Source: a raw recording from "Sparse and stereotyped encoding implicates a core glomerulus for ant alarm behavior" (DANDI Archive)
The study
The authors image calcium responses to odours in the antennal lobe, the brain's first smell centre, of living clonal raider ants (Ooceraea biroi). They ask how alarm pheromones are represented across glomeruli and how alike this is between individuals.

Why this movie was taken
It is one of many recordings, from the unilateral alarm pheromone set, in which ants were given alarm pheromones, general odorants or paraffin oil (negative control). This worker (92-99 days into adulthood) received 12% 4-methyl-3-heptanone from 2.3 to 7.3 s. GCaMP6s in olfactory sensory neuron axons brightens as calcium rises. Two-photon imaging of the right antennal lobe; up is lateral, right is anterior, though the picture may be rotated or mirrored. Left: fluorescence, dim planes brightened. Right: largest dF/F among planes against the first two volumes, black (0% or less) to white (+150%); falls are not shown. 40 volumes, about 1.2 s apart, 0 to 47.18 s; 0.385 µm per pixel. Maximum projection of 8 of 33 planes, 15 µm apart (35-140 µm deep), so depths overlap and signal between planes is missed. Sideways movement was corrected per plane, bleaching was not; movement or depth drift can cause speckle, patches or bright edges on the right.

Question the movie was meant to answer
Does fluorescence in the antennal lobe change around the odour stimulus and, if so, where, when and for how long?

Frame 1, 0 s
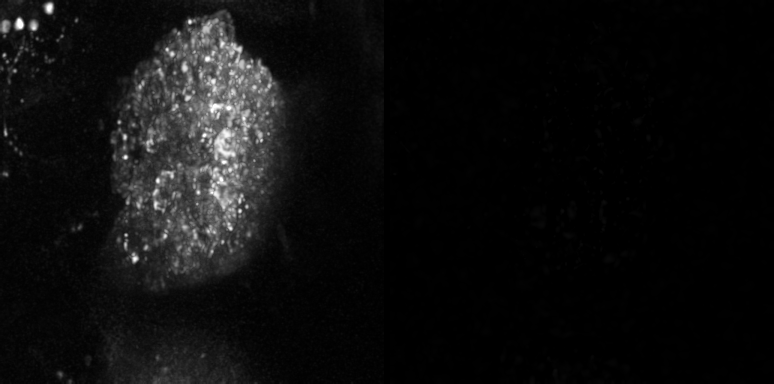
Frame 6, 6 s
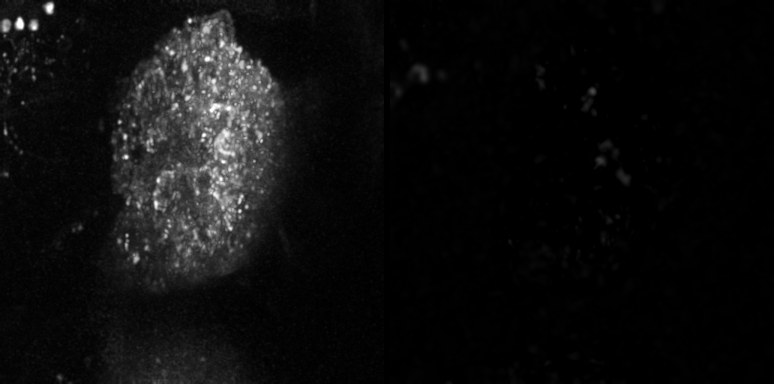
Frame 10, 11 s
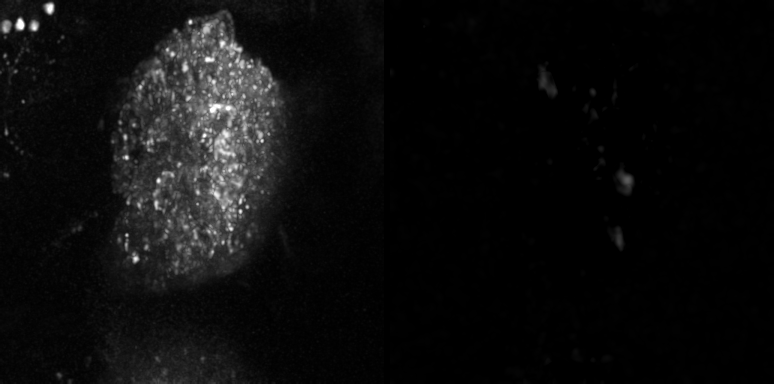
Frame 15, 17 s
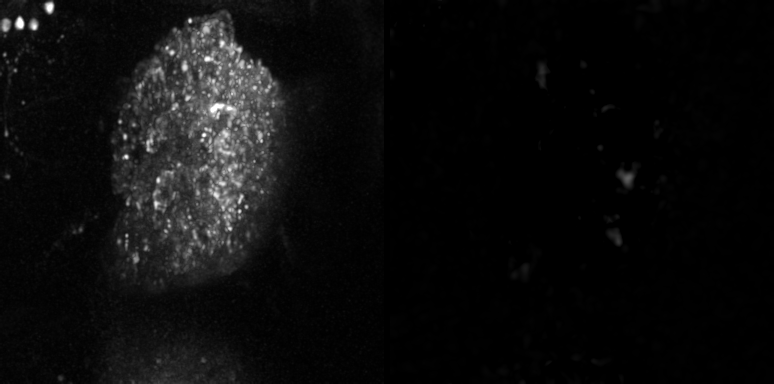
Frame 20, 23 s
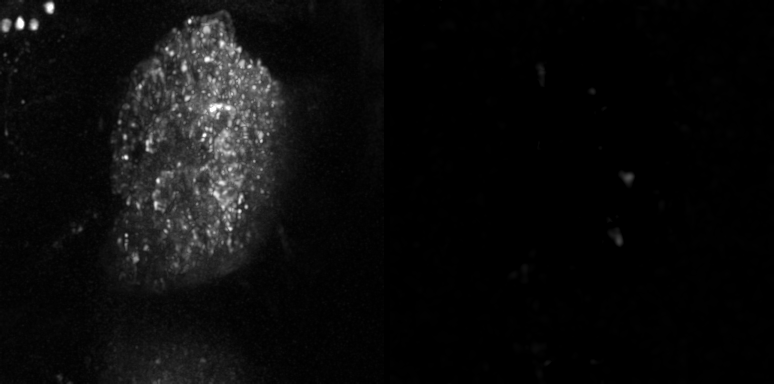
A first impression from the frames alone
Neurites outside the lobe show a brief, shared transient at odour onset. Several beads gain faintly at 3.6 s, strongly at 4.8 s, and return by about 10 s, while most neighbouring beads and the round bodies do not gain. The background places GCaMP6s in olfactory sensory axons inside the lobe, so an odour-locked event in processes outside it is unexplained. My earlier notes report the same timing in a second ketone recording of this ant, but not with 4-methyl-3-heptanol. Inference: other neurons expressing the indicator, perhaps ectopically, or stray sensory fibres are driven by the ketone or by the air pulse. It is faster and shorter than the persistent lobe sites, so it may belong to a different circuit. A brief reflex movement at odour onset could also do it.

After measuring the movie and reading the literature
Fibres outside ant smell centre flash at odour
In three of four recordings of ants given an alarm chemical (two of three ants), a few thin beaded fibres lying outside the first smell centre lit up together about two and a half seconds after the odour starts and faded to half within about four seconds, but whether the odour itself or the change of air flow caused it is untested.

The test that would settle the cause is missing: no paraffin oil or clean-air recording was available, and the raw plane holding these fibres could not be opened. What follows is therefore a claim about what is seen, in two ants.

Beaded neurites lie outside the antennal lobe in this ant, near a row of very bright round bodies that look like cell bodies. The first reader said several beads brighten briefly at odour onset. They do. Four beads, apparently along one or two fibres, go from 10-15 units to 61 at 4.8 s and fall to half by 8.5 s, while the median spot drops to 0.89 of its start. When spots are picked over the whole movie, 6 of 30 gain, and they are these beads and two weaker partners.

Movement is the obvious worry, since thin fibres sit in one plane of a sparse stack. Displacement at frame 5 is about one pixel per spot, no more than in later frames without a flash. With responding beads masked, frames just before the event show nearly the same surroundings (r about 0.93) with the beads two to four times dimmer. In the other two recordings the match is poorer, so the test is less decisive. The maximum projection could still hide a swap of planes.

The flash appears in 3 of 4 recordings with 12% ketone, from 2 of 3 ants; the fourth jumps in depth. The same four beads flash in a second recording of this ant (4 of 37 spots) and beads in a comparable place in another ant (5 of 27), with the same timing. For these beads the rise into frame 5 is the largest of each movie. Against this, the second recording has a bigger late burst in other spots (10 of 37 into frame 36), probably a depth jump.

Specificity is weak. With 12% heptanol the beads start bright, fade, and show small shared events at frames 8 and 18 but none at frame 5. With 48% heptanol another ant shows a weak rise beside a real movement. Air pulse or arousal remain possible.

Identity is inference. A larval study of an Orco-promoter GCaMP6s line reports off-target label (PMC13692247), so labelled fibres are ordinary. What I did not find in print is their stimulus-locked activity in adults. The source paper could not be opened. Short duration does not imply a separate circuit, since some lobe sites are also brief. Next: the raw planes in oil trials of the same ants, and tracing of the fibres.

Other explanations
1. Reflex movement or depth shift at odour onset, about 13%. For: depth jumps make spots appear in other2, other5 frame 6 and probably other6 frame 36. Against: displacement at frame 5 not exceptional, matched-surroundings frames dark at the beads, smooth decay over volumes, same beads in two recordings.
2. Air-pulse or valve response rather than odour, about 25%, not excluded. For: sharp onset, identical latency; no oil control; a weak rise also at frame 5 with 48% heptanol. Against: 12% heptanol in the same ant, presumably by the same valves, shows no rise at frame 5 (15 to 12), but its baseline was elevated and falling (33 at frame 1), so this is weak.
3. Arousal or startle response of a central neuron, about 30%, compatible with the best explanation. For: shared events at heptanol frames 8 and 18 and main frame 38.
4. Coincident spontaneous event, under 5%. Against: the same frame in 3 of 3 assessable ketone recordings. For: some spontaneous events exist.
5. Display, projection or dF/F artefact, about 3%. It is in the fluorescence panel and the same 8 planes are projected throughout. Averaging is not involved. A maximum projection could hide a swap of planes at a bead and misses signal between planes; without raw planes that part cannot be separated from rival 1.

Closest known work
Nearest opened: PMC13692247 (opened in part): larvae of a line expressing GCaMP6s under an Orco promoter fragment; reports off-target or leaky label in Orco-negative cells, and mouthpart fibres passing through the subesophageal ganglion to the deutocerebrum. Same: off-target label is known. Different: larval anatomy, no odour response in the passages read. Left as new: a brief stimulus-locked transient in fibres outside the lobe of adults, seen in 2 ants.
PMC11265976 (opened in part): same method, species and pheromones; glomerular responses only in the passages read.
PMC5063964 (opened in part): mosquito Orco-QF2 neurons from the labella reach the subesophageal zone, so Orco fibres outside the lobe have precedent; anatomy only in what was read, other region.
PMC13733831 (only 2,027 characters available, no match): developing ant OSN activity.
PMC2841603 (not opened): dye imaging of ant lobe odour responses, by abstract.
PMC8154038 (not opened): moth protocerebral neuropils for pheromone, by abstract.

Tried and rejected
Sideways motion was measured in neurite and lobe windows and spot by spot: not exceptional at frame 5. Depth shift was tested by matching surroundings with beads masked: not supported in the main movie, less decisive in the other two; no known depth shift was used to calibrate it, though jumps are obvious by eye in other2 and other5. Late frames in that match are weaker evidence because every neurite fades over the movie. Random-position null: the 95th percentile gain is 3-5 units in the three ketone recordings with the event; the 99th is high (16-44), probably because some random windows contain responding beads. Selection bias was tested by choosing spots over the whole movie: the event survives in all three, but in the second ketone recording a late burst is larger. Strict ketone specificity rejected: shared events with 12% heptanol, and a weak rise with 48% heptanol (10 to 25) beside a 4.75 px jump at frame 6, where the sustained-event test finds 0 of 11 spots at frame 5. Brevity compared with lobe sites: others in the main movie are also brief, so a different circuit does not follow.

